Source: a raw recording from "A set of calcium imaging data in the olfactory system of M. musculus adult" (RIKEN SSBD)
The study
In vivo two-photon calcium imaging of the adult mouse olfactory system, from sensory neurons in the epithelium and their axon terminals to mitral/tufted cells in the bulb, comparing activity during nasal airflow and during odors at several dilutions.

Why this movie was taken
It is one recording of many in the odor series, not chosen for what it shows; the "6" in its name is probably a trial number. A living, tracheotomized mouse receives artificial sniffing (one cycle per 0.6 s, inferred) and limonene 1:100 (dilution inferred from the file name). GCaMP3 is in mitral/tufted cells (dendrites in glomeruli, inferred) and brightens when calcium rises. Both panels show the same 509 x 509 µm field, 1.99 µm per pixel. Left: gray fluorescence, fixed contrast. Right: dF/F against the mean of 48-53 s; black no change, red +30%, yellow +80%, white +150% or more, blue -25%, cyan -50%. 88 frames, 0.429 s apart, cover 39.9-77.3 s of an 81 s recording. Odor onset at about 55 s is inferred from other trials, not recorded; the end is not given. Frames are 3-frame running means without motion or bleaching correction; single sniffs are not resolved, and flicker or banding may be aliasing.

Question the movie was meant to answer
Does mitral/tufted cell calcium change around limonene delivery, and if so where, when and in which direction?

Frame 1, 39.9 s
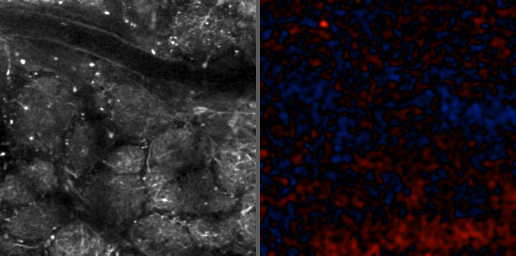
This is the glomerular layer of a mouse olfactory bulb, where each rounded island of neuropil is a glomerulus. From other work, sensory axons expressing one type of odorant receptor converge on a glomerulus and release glutamate onto the apical tufts of its mitral and tufted cells, while juxtaglomerular interneurons and receptor-driven feedback limit that input. GCaMP3 probably marks those tufts here: fine processes fill the glomeruli, separated by dim seams where unlabelled interneurons and glia would lie, and a large blood vessel crosses the field as a dark, unlabelled channel.

Airflow alone can drive this circuit, because many sensory neurons respond to mechanical stimulation as well as odor, so artificial sniffing should already supply rhythmic input. Limonene will test which glomeruli add calcium to that background and which lose it.

For now, well before the inferred odor onset, the mitral/tufted cells are near their reference level. Calcium signal is slightly higher in the glomeruli farthest from the vessel and slightly lower beside it, but these weak differences run in bands across glomerular borders. They probably reflect sniff-locked activity sampled at different phases of the scan, or slight tissue movement, rather than glomerulus-specific signalling. No glomerulus stands out as selectively active.

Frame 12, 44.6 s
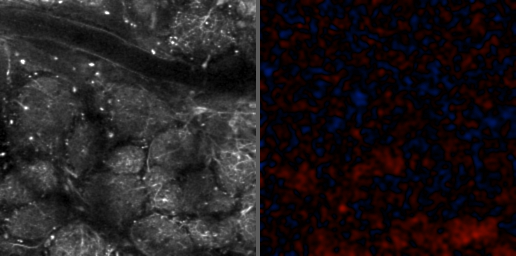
The mitral/tufted cells are still in their airflow-only state, and their calcium stays close to reference with no large response. The weak excess now fits individual glomeruli better than before. It is clearest in the glomeruli at the far edge from the vessel, where it wanes to about 2% near 42 s and returns to about 10% by 44.2-44.6 s, and fainter in the small, bright glomerulus near the middle of the field, where it also comes and goes. The slight deficit beside the vessel has faded.

This qualifies my earlier reading: scan-phase banding cannot easily explain a patch that keeps returning to the same glomerulus. Glomeruli probably differ in airflow drive, since all tufts in one share the same receptor-defined input and could fluctuate together. A rise that fades and returns fits slow focal drift less well, although it does not exclude small movement. Because the reference comes from 48–53 s, an excess means only that this glomerulus is brighter now than it will be just before odor, not that it is being newly activated.

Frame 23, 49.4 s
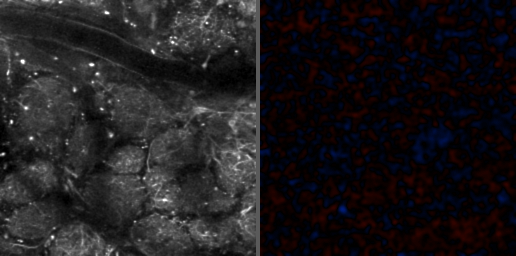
The mitral/tufted cells remain in their airflow-only state, with calcium moving a little either side of reference and no glomerulus holding a response. The excess in the glomerulus farthest from the vessel fell within about two seconds, leaving only a trace. A faint deficit then spread over much of the field around 46–47 s, clearest in the fibrous glomerulus at the side of the field, and gave way to a faint, broad rise near 48.5 s.

This weakens my case for a stable, glomerulus-specific airflow drive: the far-edge excess was temporary, and the later swings span many glomeruli. Shared changes like these could reflect aliased sniff-locked input, a common change in network excitability, or slight focal movement; the movie cannot separate them. The near-zero map at 49.4 s is partly built in, because the reference window has begun. These swings, well under 30%, set the background that a limonene response must exceed.

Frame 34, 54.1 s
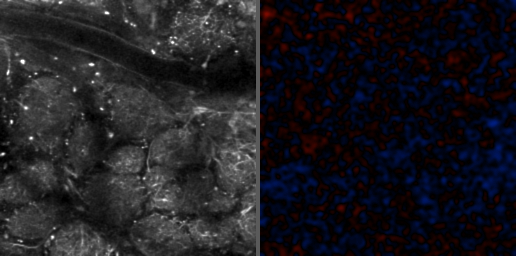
The mitral/tufted cells are still driven by airflow alone, and no glomerulus begins a lasting response. Small calcium swings continue, sometimes confined to one glomerulus. The one beside the small, bright central glomerulus is slightly low at 49.4 s, slightly high at 51.9 s and near reference again half a second later. The cluster of small glomeruli at the opposite side and the fibrous glomerulus also dip and recover, both ending slightly low.

This softens my emphasis on shared, field-wide swings: tufts in one glomerulus probably sometimes fluctuate together through common receptor-neuron input. Sniff aliasing could still mimic this, because each glomerulus is scanned at its own moment in the cycle. Two tiny spots that brighten at 51.9–52.4 s could be single processes or slight tissue shift.

At 54.1 s the reference window has ended, so a near-zero map is no longer built in: the baseline still holds, with no visible limonene response.

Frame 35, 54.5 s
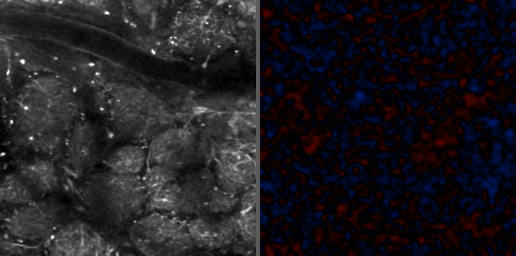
The mitral/tufted tufts of one glomerulus, the neighbour of the small, bright central one, gain a little calcium, moving from mixed, near-reference values to a faint rise across much of its neuropil. The fibrous glomerulus beside it stays slightly low, so the two differ in direction, as expected if each follows its own receptor-defined input and local inhibition. The rise is well under 30%, however, and this same glomerulus rose about as faintly at 51.9 s and lost it within half a second.

I therefore read this as another airflow-state fluctuation, or aliased sniffing, rather than a limonene response. The inferred onset is only about half a second away and uncertain, so an early odor response cannot be excluded. A real one should persist or grow over the next sniffs; a fluctuation should fade. The other glomeruli show no clear change beyond their usual flicker.

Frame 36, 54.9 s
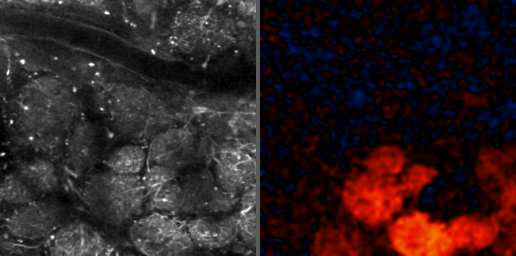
Limonene appears to have reached the nose: mitral/tufted tufts in a group of neighbouring glomeruli load with calcium within one frame. The rise is strongest, roughly 40%, in a glomerulus at the edge farthest from the vessel. It is about 20-30% in the one beside it, the large glomerulus adjoining the small, bright central one, and a small neighbour; the central one rises nearly 20%, and the fibrous one and a glomerulus on the opposite side about 10%. Signal fills whole glomeruli and stops at their borders, as expected if receptor neurons carrying limonene-sensitive receptors release glutamate onto all tufts together.

A dim glomerulus enclosed by this group stays near reference, so the drive is selective. The central one's neighbour, which rose faintly at 54.5 s, does not join, supporting my reading of that rise as a fluctuation.

Quiet glomeruli nearer the vessel may only lag, because scanning row by row could catch the onset partway. Frame averaging probably also understates this first rise and could make it appear up to a frame early.

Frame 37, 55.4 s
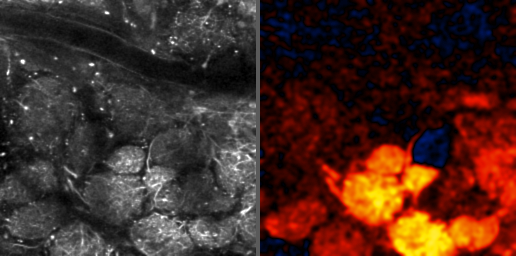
Limonene now drives the bulb in two directions: the mitral/tufted tufts already responding load more calcium, while those of one glomerulus begin to fall below their airflow level. The large glomerulus, its small neighbour and the strongest far-edge one reach about 70%; the central one climbs to roughly 50%, and the fibrous one to about 30%. Weaker rises of about 20% fill two glomeruli on the opposite side. Thin processes beside the large and small responding glomeruli also brighten, probably dendrites of active cells.

The central one's other neighbour, which rose faintly at 54.5 s, drops by only about 5%, but the loss matches its borders. Airflow therefore probably kept its tufts partly active. Limonene-driven interneurons may now inhibit them, or their receptor-neuron drive may have fallen: elsewhere, suppressed mitral/tufted calcium nearly always came with reduced glutamate input (PMC8059884). Its appearance one frame after excitation cannot decide, because averaging and indicator decay blur the delay.

The dim enclosed glomerulus gains only about 10%, far less than the tufts around it, and is not suppressed, so proximity alone does not cause suppression. Across the vessel there is still no clear response, which makes a mere scan lag less likely.

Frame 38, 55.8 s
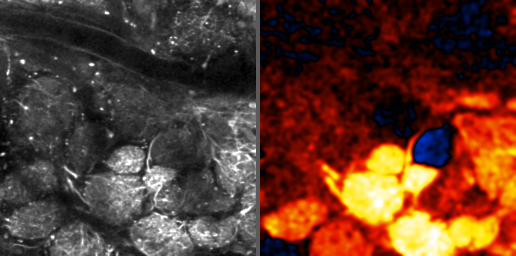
Limonene keeps building calcium in the mitral/tufted tufts, while suppression stays confined mainly to one glomerulus. The large glomerulus, its small neighbour and the strongest far-edge one now exceed 100%, the central one nears that level, and the fibrous one roughly doubles to about 60%. The two on the opposite side pass 30%. Weaker responders may be receiving lower-affinity receptor input, but continued growth need not mean faster firing: three-frame averaging alone turns an abrupt rise into a ramp of about this length, and calcium may also sum over successive sniffs.

The suppressed glomerulus falls further, to around -10%, while a process along its border brightens. Opposite changes so close together argue against focal drift, and stray light from active neighbours could hide part of the loss. A second frame of decline makes this more than flicker, whether it comes from inhibition or from reduced receptor-neuron input.

The dim enclosed glomerulus climbs to roughly 25%, a patchy signal that reflects either its own modest drive or active neighbouring neuropil out of focus. Tissue across the vessel remains without a clear response.

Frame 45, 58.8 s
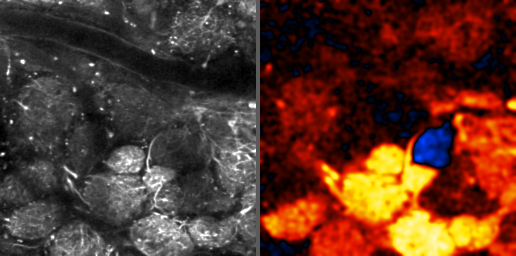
Limonene excitation peaks about 1.5 s after its first visible rise, then weakens while suppression deepens. Calcium in the strongest tufts reaches roughly 140-150% at 56.2–56.7 s and eases to about 90–100% by 58.8 s; the fibrous glomerulus climbs to nearly 80% before falling by half, and a strip of processes between it and the vessel loads to about 45%. Receptor-neuron adaptation, feedback inhibition of their terminals, or growing interneuron inhibition could each cause the decline.

The suppressed glomerulus falls from about -10% to -15%, so the odor has probably not simply ended. Inhibition may outlast peak excitation, its receptor input may still be falling, or less stray light from fading neighbours could expose more of the loss.

The dim enclosed glomerulus rises to roughly 30%, then falls to about 10% by 58.4 s, while its neighbours keep half to three-quarters of their peak. Stray light from them should have faded only as fast as they did, so I now favour brief drive of its own, perhaps cut short by inhibition.

A large glomerulus on the opposite side holds a faint rise. Across the vessel, one glomerulus begins to gain calcium from about 58 s and reaches roughly 15%, well outside its airflow swings, so a late response has probably started.

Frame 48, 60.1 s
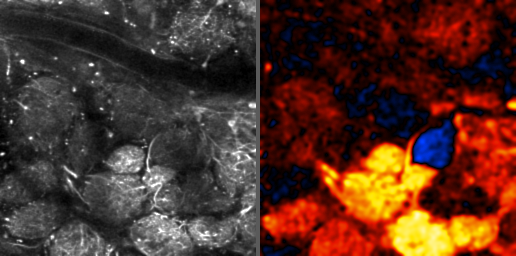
Limonene excitation keeps easing, but each glomerulus follows its own time course. The mitral/tufted tufts of the strongest far-edge glomerulus and its neighbour lose only about a tenth of their rise, whereas the large glomerulus fades from about 90% to 73%, more on its outer side. Of the two weaker responders on the opposite side, the outer one falls from nearly 50% to 30% while the other barely changes. Such differences fit receptor input and inhibition local to each glomerulus better than bleaching or uniform focal drift.

The suppressed glomerulus holds near -15%, so its loss has levelled off without recovering. The glomerulus between it and the vessel dips by about 3%, and the cluster of small glomeruli at the opposite side loses its weak rise and returns near reference. Weak inhibition could be widening, but these dips resemble the airflow-only swings.

Across the vessel, the late glomerulus keeps its rise of about 15% throughout, strengthening the case for a late response. The large glomerulus on the opposite side, by contrast, loses about a third of its faint rise.

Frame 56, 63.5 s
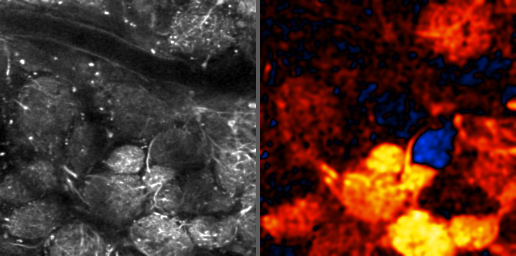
The mitral/tufted network is still redistributing its limonene response: a late glomerulus strengthens while several early ones fade. Across the vessel, the tufts that had risen to about 15% roughly double their calcium, to about 30%, rising mostly by 62.3 s and then holding. A process at their border brightens too, probably a dendrite of the same cells. This rise fills the glomerulus and far exceeds the airflow swings, so I now accept a late response. Slow odor build-up at lower-affinity receptors, or release from inhibition, could delay it; a local focal shift is less likely.

The large early responder meanwhile falls to about 56%, and the inner weak responder on the opposite side declines by nearly half, whereas the strongest far-edge glomerulus stays near 85-90%. Decay is therefore glomerulus-specific.

The suppressed glomerulus stays near -15%, so its inhibition or input loss persists. The fainter deficits elsewhere wax and wane, weakening my suggestion that inhibition was spreading.

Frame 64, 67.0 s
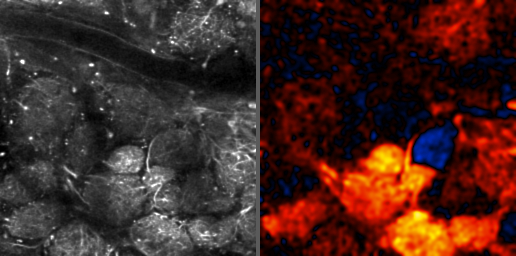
The limonene response winds down across the network, and its final fall may be starting at the far edge. After its high near 63 s, the late glomerulus across the vessel falls from about 30% to 17%, and the large one declines from about 56% to 42%. The strongest far-edge glomerulus holds near 80-90% until 66.1 s, then loses about 20 points in the last frame alone, to 56%; its neighbour drops by a fifth in the same frame. The central glomerulus slips only to about 68%, and the fibrous one stays near 20-25%. My earlier picture of activity shifting toward a late glomerulus therefore held only briefly.

The suppressed glomerulus stays below reference, but its deficit lightens slightly, from about -14% to -11%. Weaker excitation alongside slightly weaker suppression would fit falling odor drive; receptor-neuron adaptation could do the same with limonene still present. The slow part of the decline looks like adaptation, whereas the far edge's sudden loss could be the first sign of odor leaving. Those glomeruli also led at onset, as expected if their rows are scanned later in each frame.

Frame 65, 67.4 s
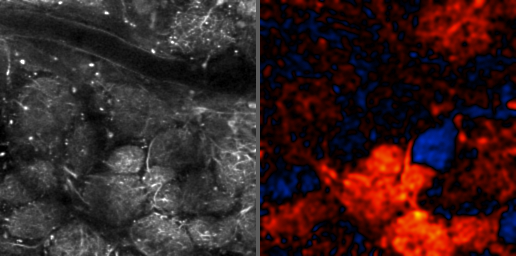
Limonene drive probably drops sharply here: the mitral/tufted tufts of all the strong responders lose calcium together within one frame. The strongest far-edge glomerulus falls from about 56% to 33%, the central one from about 68% to 35%, the large one and its small neighbour drop to about 30%, and the fibrous one loses half its remaining rise. Earlier decay differed between glomeruli, so this shared step suggests a common cause such as odor leaving the nose, and confirms that the far edge's loss a frame ago was its leading edge. The speed is plausible for GCaMP3, which decays within about a quarter of a second in other cells (PMC4630588), once firing falls.

The suppressed glomerulus stays near -12%, which argues against a uniform focal shift. Its tufts may still be inhibited, or may need several sniffs to reload calcium. The late glomerulus across the vessel keeps its weak rise of about 15%.

The cluster of small glomeruli on the opposite side dips slightly, so a field-wide airflow swing could contribute. Odor removal predicts continued decline, then recovery of the suppressed tufts.

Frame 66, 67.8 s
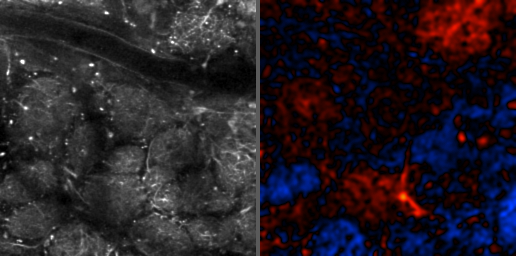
Limonene drive has probably ended: calcium in most early-responding mitral/tufted tufts collapses to near or below the airflow baseline. The strongest far-edge and central glomeruli, both near 35% a frame ago, now sit about 5% below reference, and the large glomerulus keeps only about 10%. The suppressed glomerulus recovers partway, to roughly -8%, as expected if odor-driven inhibition is lifting or its own input is returning.

Some glomeruli overshoot further: the inner weak responder and the cluster of small glomeruli on the opposite side fall 5-10% below reference. Lingering inhibition or adapted receptor neurons could leave them less driven by airflow than before odor.

The late glomerulus across the vessel, however, holds its rise near 15% while the others collapse, so its tufts are still driven by something the early responders do not share.

The fall is fast, but GCaMP3 decays within about a quarter of a second in other cells (PMC4630588), so it needs no cause beyond firing that stops. A process by the small responder now stands out because it keeps its calcium, about 55%, while the tufts around it empty; it is probably a dendrite.

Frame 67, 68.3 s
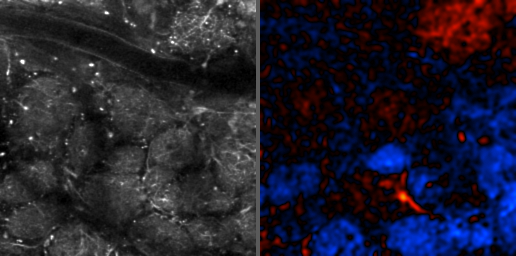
The mitral/tufted network now shows a near-reversal of its limonene pattern: tufts that had been strongly excited fall below their airflow level, while the suppressed ones recover. The strongest far-edge glomerulus drops to about -17% and the small central one to about -22%, and the fibrous one deepens to about -15%. The large glomerulus keeps only a trace. The suppressed glomerulus returns close to reference, so bleaching or a uniform focal shift is unlikely to explain the undershoot.

Losing calcium below baseline suggests that airflow had kept these tufts partly active. Adapted receptor neurons, lingering inhibition or the cells' own after-hyperpolarization may now weaken that drive, while the formerly suppressed tufts are released from odor-evoked inhibition or regain their input.

The late glomerulus across the vessel still holds nearly 15%, so its activity is uncoupled from the early responders. The bright process by the small responder persists at about 55-60% while the surrounding neuropil falls; it is probably a slowly clearing dendrite.

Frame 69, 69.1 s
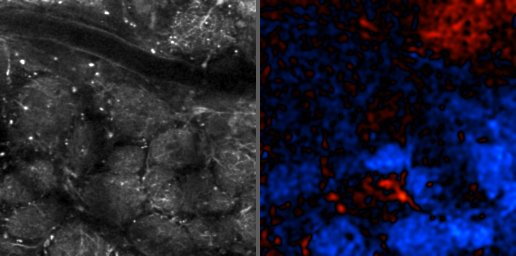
The mitral/tufted network settles into its post-limonene undershoot. The steep fall is over, but calcium has not returned to the airflow level. Tufts of the strongest far-edge and small central glomeruli stay near -20%, while the fibrous one deepens from about -15% to -22% and a faint deficit widens around it. The outlying cluster on the opposite side stays slightly low. The formerly suppressed glomerulus stays near reference, again arguing against bleaching or a uniform focal shift. Adapted receptor neurons or lingering inhibition could hold early responders down while artificial sniffing continues, though overlapping frame averages make this plateau look steadier than it is.

The late glomerulus across the vessel stays slightly above 10%, still following its own time course.

The bright process beside the small responder dims from roughly 60% to 40% without moving, and only patches of the large glomerulus stay positive. That gradual loss favours a dendrite clearing calcium over tissue displacement. Two small spots on the other side of the large glomerulus brighten meanwhile, probably other processes that are still active.

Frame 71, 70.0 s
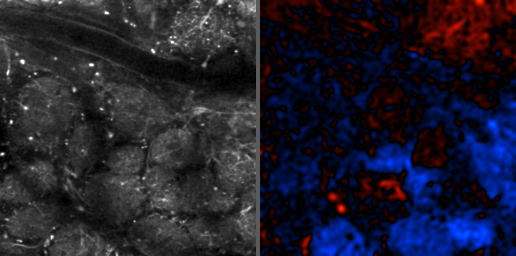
The formerly suppressed mitral/tufted tufts now move marginally above their airflow level while most early limonene responders stay below theirs. The rise, only about 3%, begins along this glomerulus's edges at 69.6 s and fills it by 70.0 s, stopping at its borders. This may be a mild rebound: tufts freed from odor-evoked inhibition, or no longer held down by now-quiet neighbours, could respond more strongly to airflow. Yet the same glomerulus rose as faintly before odor, and overlapping averages make two frames weak evidence, so an ordinary fluctuation remains equally possible.

The early responders begin to recover at different rates. The fibrous glomerulus eases from about -22% to -14%, the small central one to -16% and the strongest far-edge one to -14%, whereas the far-edge neighbour barely changes. Recovery therefore probably depends on local input and inhibition.

The process beside the small responder dims further, to roughly 20%, and shortens as its thin end fades, again favouring calcium clearance. The late glomerulus across the vessel becomes patchier but remains active, near 10%.

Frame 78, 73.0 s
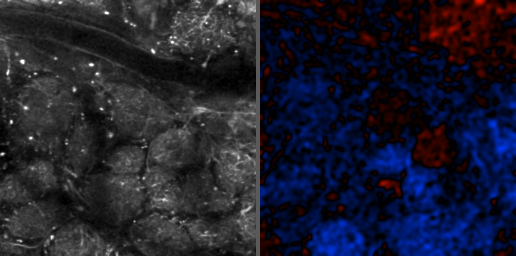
The formerly suppressed mitral/tufted tufts stay slightly above their airflow level for about 3 s, wavering between about 1% and 7% and standing near 5% at 73.0 s. The excess weakens at 70.4 and 72.1 s but always fills the same glomerulus. The similar rise before odor lasted only about half a second, so a mild rebound from lifted inhibition or restored input is possible; at this size, slow airflow variation explains it as well.

Meanwhile the early responders' undershoot shallows, fastest where it was deepest. The far-edge neighbour eases from about -21% to -8% and the fibrous glomerulus from -14% to -8%, while the small central one and the inner weak responder stay near -14%. Adaptation or inhibition in their circuits is probably wearing off over seconds. A faint deficit of about 5%, however, reaches the large glomerulus on the opposite side; it could be bleaching, slight drift or a shared airflow swing.

The bright processes around the large glomerulus fade at unequal rates, fitting gradual calcium clearance. Across the vessel, the late glomerulus weakens slightly but stays active, around 8%.

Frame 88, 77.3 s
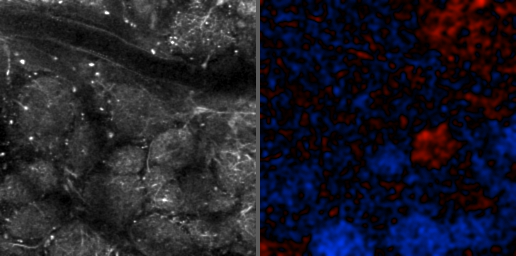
The mitral/tufted network moves back toward its airflow state unevenly and is not fully there when the movie ends. Deficits ease in the fibrous glomerulus to about -4% and in the small central one to about -10%, and across much of the opposite side, but stay near -10 to -15% along the edge farthest from the vessel. Adaptation or inhibition may wear off at different rates.

The formerly suppressed glomerulus swings rather than building steadily: it nears baseline at 75.2 s and reaches about 10% at 77.3 s. Its crests, roughly 1.5 s apart, match the expected alias of 0.6 s sniffs, so airflow-locked input probably contributes, and rebound is less secure. The glomerulus between it and the vessel also sits about 5% high near 76 s.

A curved process on the large glomerulus's border, which linked to the one that cleared beside the small responder, fades by 73.9 s and reappears in place at about 15% by 76.0 s. Simple calcium clearance cannot explain that return; renewed activity or a small focal movement fits better.

The late glomerulus still holds about 7%, some 9 s after the probable odor end. Prolonged activity, altered airflow drive or local focal drift could sustain it.

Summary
In the olfactory bulb, each glomerulus relays one receptor type's input to its mitral/tufted tufts, while local interneurons shape that relay (known from other work). Under airflow alone (39.9-54.5 s), tuft calcium stayed near reference with weak swings. At 54.9 s neighbouring glomeruli loaded calcium together, and the strongest reached about 140-150% at 56.2-56.7 s. From 55.4 s one adjacent glomerulus fell below its airflow level, settling near -15%, through odor-driven inhibition or loss of its own input. Excitation then declined at different rates in different glomeruli, while a glomerulus across the vessel rose late, from about 58 s to nearly 30% by 62.3 s. At 67.0-68.3 s the early responders collapsed together and most fell below reference, down to about -20 to -25%, as the suppressed glomerulus recovered. This shared step probably marks odor removal. By 77.3 s recovery was incomplete: several early responders remained about 10-15% low, and the formerly suppressed and late glomeruli were slightly (under 10%) above reference.

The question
Yes: mitral/tufted calcium changes around the inferred limonene delivery, in both directions. Increases begin at 54.9 s in selected glomeruli and are broad and strong by 60.1 s, far above the airflow swings at 39.9-54.5 s. A decrease, restricted mainly to one glomerulus, appears at 55.4 s and persists at 60.1 s. Many early responders reverse below reference at 68.3 s, while the glomerulus across the vessel keeps part of its rise.

The movie answers where, when and in which direction clearly, but attributes the change to limonene only partly. Two other limonene trials of this field repeat the excitation, suppression, shared collapse and undershoot, with onset and offset within about a frame or two, so the pattern follows the trial schedule. Odor timing is still inferred and there is no blank. Sniff-by-sniff timing and small late changes remain unresolved, and frame averaging blurs onset and offset by about a frame.

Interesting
1. One suppressed glomerulus borders strong responders, whereas the dim enclosed one was excited briefly, to about 30%. Inhibition may follow specific connections: elsewhere, strong lateral inhibition came from only about 5% of surrounding sites, without spatial order (PMC6367436). Yet suppressed mitral/tufted calcium nearly always accompanied reduced glutamate input in other work (PMC8059884), so limonene may instead reduce this glomerulus's own drive. I am confident of the suppression, unsure of its cause. Test: image receptor-neuron terminals and tufts together, then block GABA receptors locally.

2. The glomerulus across the vessel rose seconds late and kept a small excess (about 15% at odor end, 7% by the last frame). In the two other trials it also rose late and outlasted the collapse, but only to about 10%. This could reflect slow or low-affinity input or network-driven activity; focal drift is less likely to recur. Confidence is fairly high for the late rise, moderate for its persistence. Test: record odor concentration, vary dilution and add a structural marker.

3. Early responders undershot after the odor, suggesting lost airflow drive through adaptation, lingering inhibition or after-hyperpolarization. The undershoot is clear, recurs in both other trials, and far exceeds the change of about 1% in unresponsive tissue, so bleaching is a minor part; the slow tail is less certain. Test: stop airflow after odor; if the undershoot is lost airflow drive, it should match the no-airflow level or lie above it.

